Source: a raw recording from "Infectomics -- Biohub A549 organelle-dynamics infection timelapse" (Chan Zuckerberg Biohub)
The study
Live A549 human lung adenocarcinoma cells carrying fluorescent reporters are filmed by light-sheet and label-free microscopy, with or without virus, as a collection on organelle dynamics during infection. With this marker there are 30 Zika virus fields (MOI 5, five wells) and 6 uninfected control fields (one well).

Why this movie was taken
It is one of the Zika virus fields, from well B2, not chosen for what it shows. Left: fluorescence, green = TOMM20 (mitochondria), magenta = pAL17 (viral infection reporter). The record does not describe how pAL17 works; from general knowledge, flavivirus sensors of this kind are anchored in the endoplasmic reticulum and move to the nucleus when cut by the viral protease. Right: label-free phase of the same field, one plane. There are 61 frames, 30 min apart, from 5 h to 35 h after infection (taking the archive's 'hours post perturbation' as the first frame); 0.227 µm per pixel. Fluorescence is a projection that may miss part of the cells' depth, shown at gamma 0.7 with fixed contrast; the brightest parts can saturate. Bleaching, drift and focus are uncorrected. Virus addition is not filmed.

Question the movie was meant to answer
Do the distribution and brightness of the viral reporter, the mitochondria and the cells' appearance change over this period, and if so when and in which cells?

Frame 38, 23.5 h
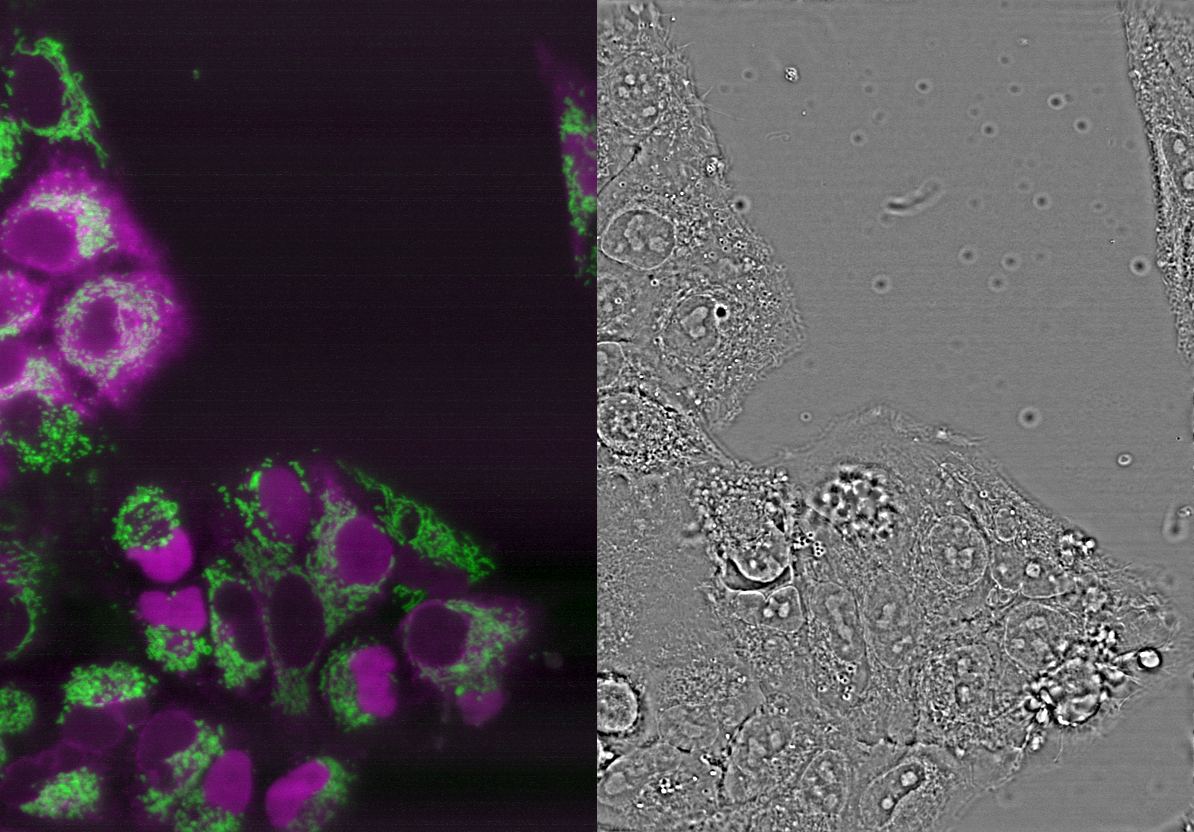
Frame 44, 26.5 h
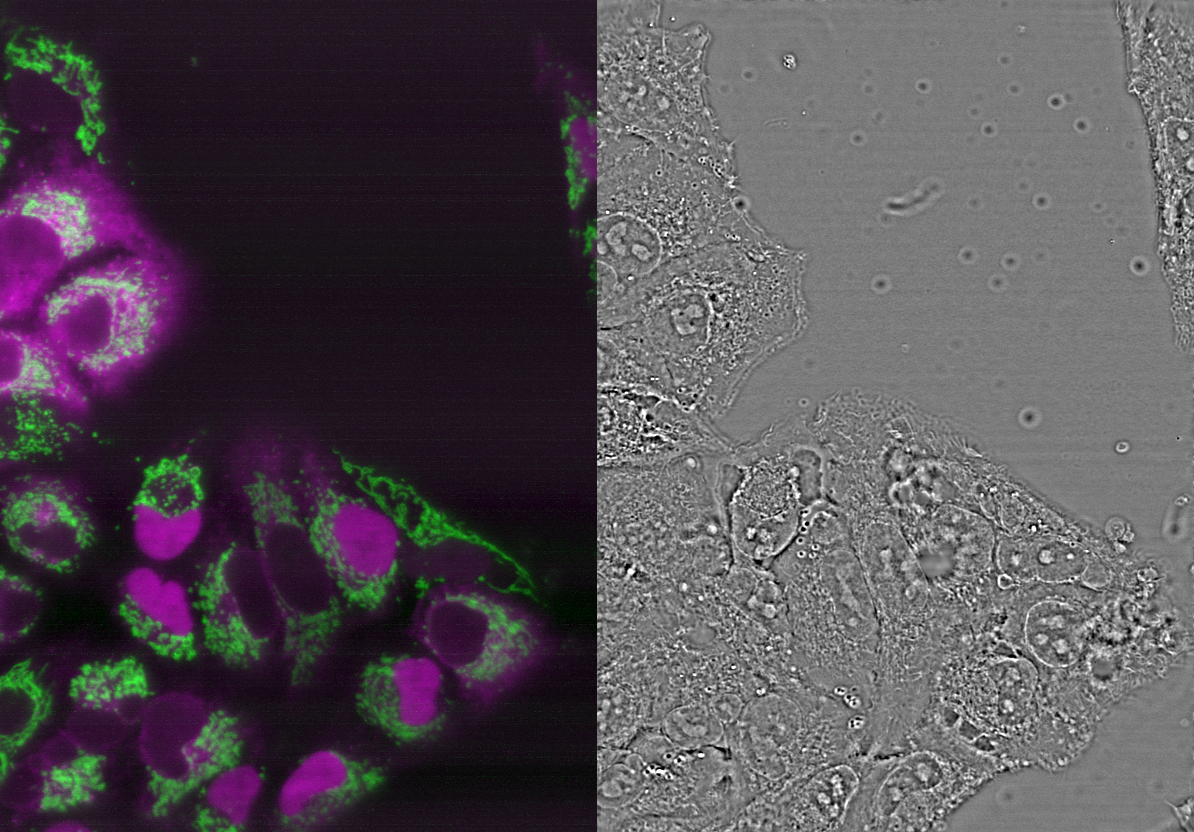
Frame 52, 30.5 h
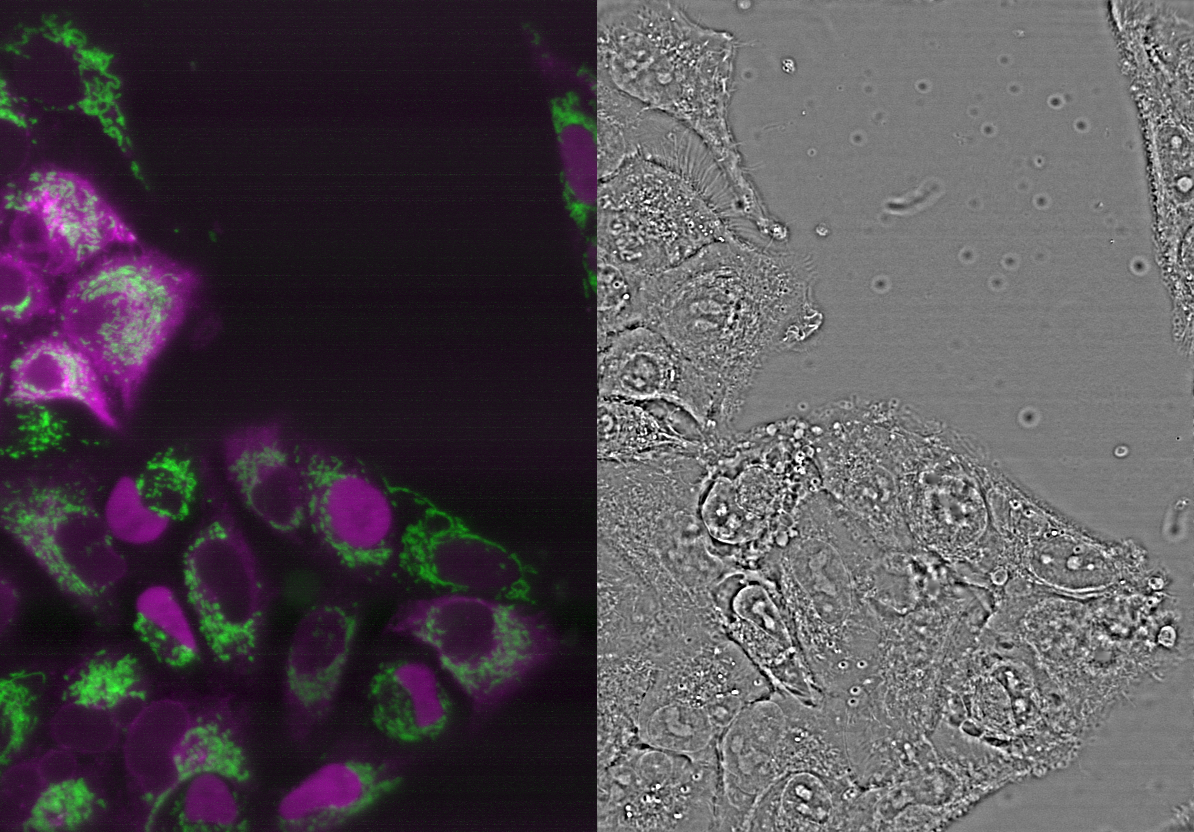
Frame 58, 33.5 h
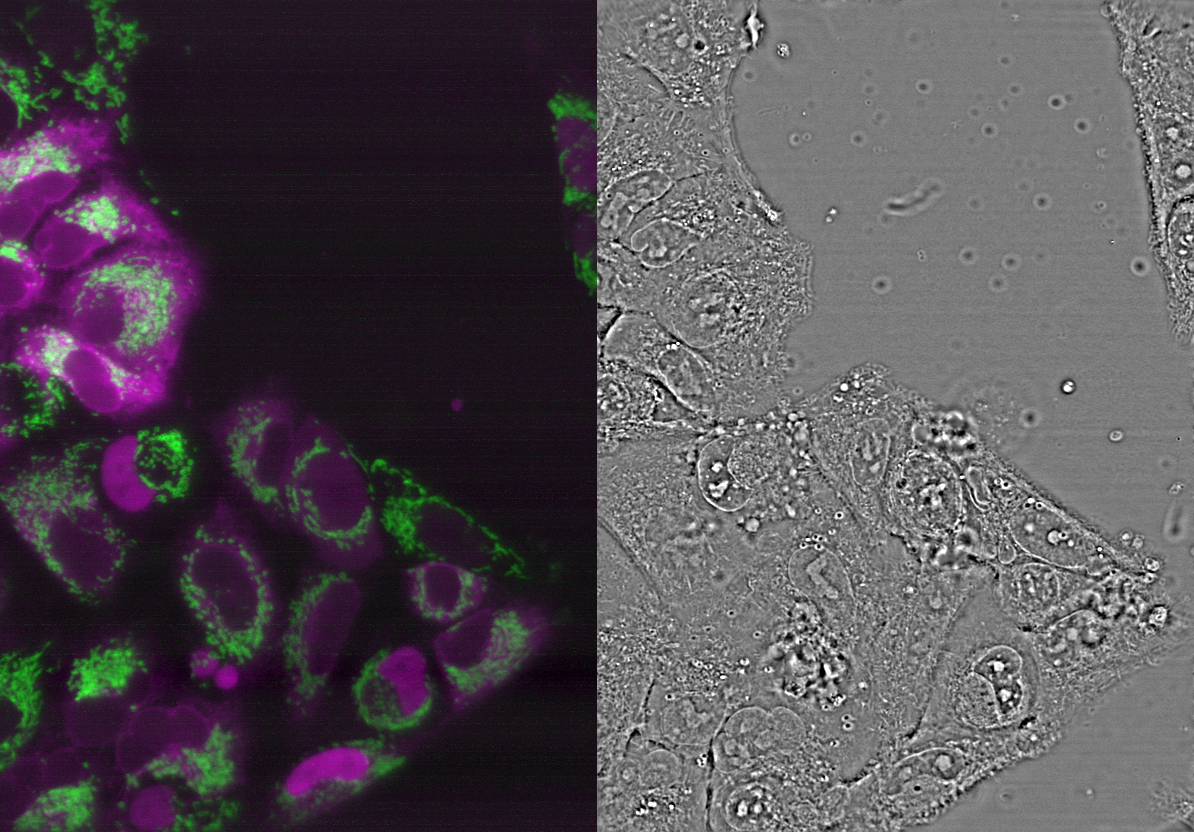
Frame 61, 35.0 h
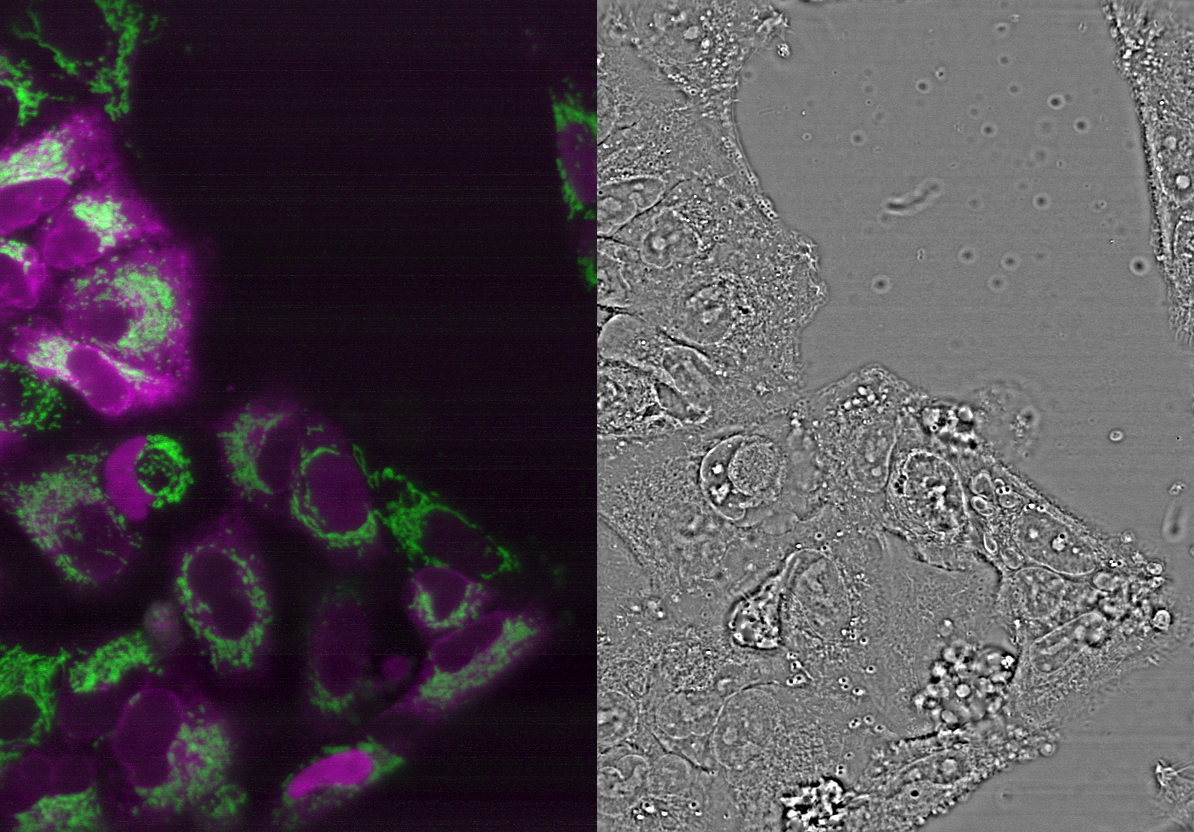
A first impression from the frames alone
A strongly reporter-filled nucleus loses most of its pAL17 within about an hour while the cell survives. Seen: the nucleus is intermediate at 33.0 h and dim at 33.5 h, with the nuclear outline kept and no rounding through 35 h; other filled nuclei stay bright over the same frames. Per the earlier notes, signal falls to under a fifth of its peak. Inference: so fast a loss needs export, leakage through a transient nuclear-envelope rupture, or rapid degradation, rather than slow decline in synthesis. Endpoint scoring of nuclear pAL17 would call this cell uninfected.

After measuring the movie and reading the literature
Nuclei spill infection sensor, and most refill
In Zika-exposed lung cancer cells whose nuclei had filled with an infection sensor, three cells lost much of it from the nucleus without dividing or bursting, four times in all, and refilled after three of the four losses, which looks like a nuclear envelope that tears and reseals and means a dim nucleus need not be an uninfected one.

What this cannot show comes first. There is no envelope or second nuclear marker, and the control opened has no sensor-filled nuclei. A membrane hole, and any role of Zika virus, are therefore untested.

What is seen is a sensor leaving the nucleus. In the first reader's cell the nuclear signal fell 60% within an hour, to about a quarter of its peak, while the nuclear outline and mitochondria stayed intact to 35 h. The sensor spread evenly through the cell. Over the last step the nucleus lost 55k units and the whole-cell total stayed level. Two hours earlier, at 31 h, the same cell had a smaller loss: nucleus down a third, cytoplasm up, nuclear-to-cytoplasmic ratio 5.5 to 2.6, back to 4.9 half an hour later.

The accounting is not perfect. At two other steps the whole cell also lost signal (34k of 70k; 35k of 56k), and the cell's total halved over 5.5 h. Two of three reference nuclei held their brightness; the third belonged to a cell that was dying.

A detector that finds these events was run on four other Zika movies and one control. It added two cells, both in well A3. In the first, the nucleus went 74.5, 41.4, 78.0 in three consecutive frames with nucleus and nucleoli in place; the signal in a wide disc changed only 6%. The second is weaker: it dimmed over 3.5 h as its nucleus spread and moved, a cytoplasmic patch rose as it fell but did not drop when it refilled, and depth or shape could contribute. The total is 3 cells and 4 losses, with refilling after 3 of 4, in 2 of 5 Zika movies. Remaining viewed hits were mainly divisions, deaths or tracking slips.

Could processing create this? A projection that misses depth could dim a nucleus, and the 30-min interval hides the onset. It would not by itself raise the cytoplasm in the same frame, so I rate it unlikely for the main cell and A3 cell 1, but open for A3 cell 2.

Spill, equalisation and refilling match interphase nuclear rupture and repair in lamin-deficient cells (the nearest paper opened) and blebbed nuclei. That is my explanation, at about 75%. A reversible pore defect is the main rival, since Zika protease is reported to damage nucleoporins. The last loss could also precede death.

What is left as new is modest: the known pattern, read from an infection sensor. In this movie, an image at 33.5-35 h would have scored a formerly filled nucleus as dim.

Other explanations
- Leaky pore, failed import or active export without a hole: about 15%. Zika protease is reported to alter nucleoporins. Recovery within 30 min makes it less likely but does not separate the two.
- Degradation as sole cause: about 3% for the main steps, because cytoplasm rose and the frame 57-58 total was level. Net loss does contribute to the longer decline.
- Early death: possible for the main cell's last loss only, about 20%, and compatible with rupture. No blebbing by 35 h. Both A3 cells refilled.
- Depth, focus or nuclear flattening in the projection: about 5% for the main cell and A3 cell 1, about 30% for A3 cell 2, which spread and moved while dimming. Focus alone should not raise cytoplasm.
- Mitosis: <2%; the phase nucleus persists.
- Cell replacement: <2%; continuous in every frame.
- Bleaching or exposure: about 1% for the steps; neighbouring nuclei did not step down.

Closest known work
- Nearest, PMC4962089 (passages opened): live NLS-fluorescent-protein imaging of spontaneous, repeated nuclear ruptures in lamin A/C-deficient cells. Same: abrupt nuclear loss and recovery (half-times 13 and 67 min). It warns that focus changes mimic rupture and used a second nuclear marker, which is absent here. Differs: no virus, lamin-deficient cells.
- PMC13761373 (passages opened): repeated NLS-GFP ruptures at blebs of mouse fibroblast nuclei; no infection.
- PMC7354628 (passages opened): NS2B3 and nucleoporin damage and distended envelopes in fixed Zika-infected cells; no live spill and refill in the passages read.
- PMC9640912 (passages opened): live ER-anchored flavivirus protease sensor; nuclear rise reported, no loss in the passages read.
- PMC12336820 (passage opened): flavivirus protease reporters; no hits for 'leak' or 'rupture'.
- Abstracts only: PMC8657813, PMC10933478.
What is left as new: the same spill-and-refill pattern, in 3 cells, read from a viral infection sensor in a Zika-exposed culture. The mechanism is not new.

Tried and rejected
- Field-wide dimming: rejected for the steps; two of three reference nuclei did not drop, and the third was in a dying cell.
- Degradation alone: rejected for the main steps, though net loss accompanies two of them.
- Division or replacement: rejected from frame-by-frame images.
- 'Under a fifth of peak': measured about a quarter.
- Hits in other movies: viewed and discarded as divisions, deaths, object changes or slips. A3 frame 57 is a breaking-up nucleus. B3 frame 39 vanishes without refilling and was not resolved.
- Rate comparison with controls: not possible.
- Strict conservation in A3: 70-px disc fell 14% and 90-px disc 6% in cell 1; disc total fell by a third in cell 2.

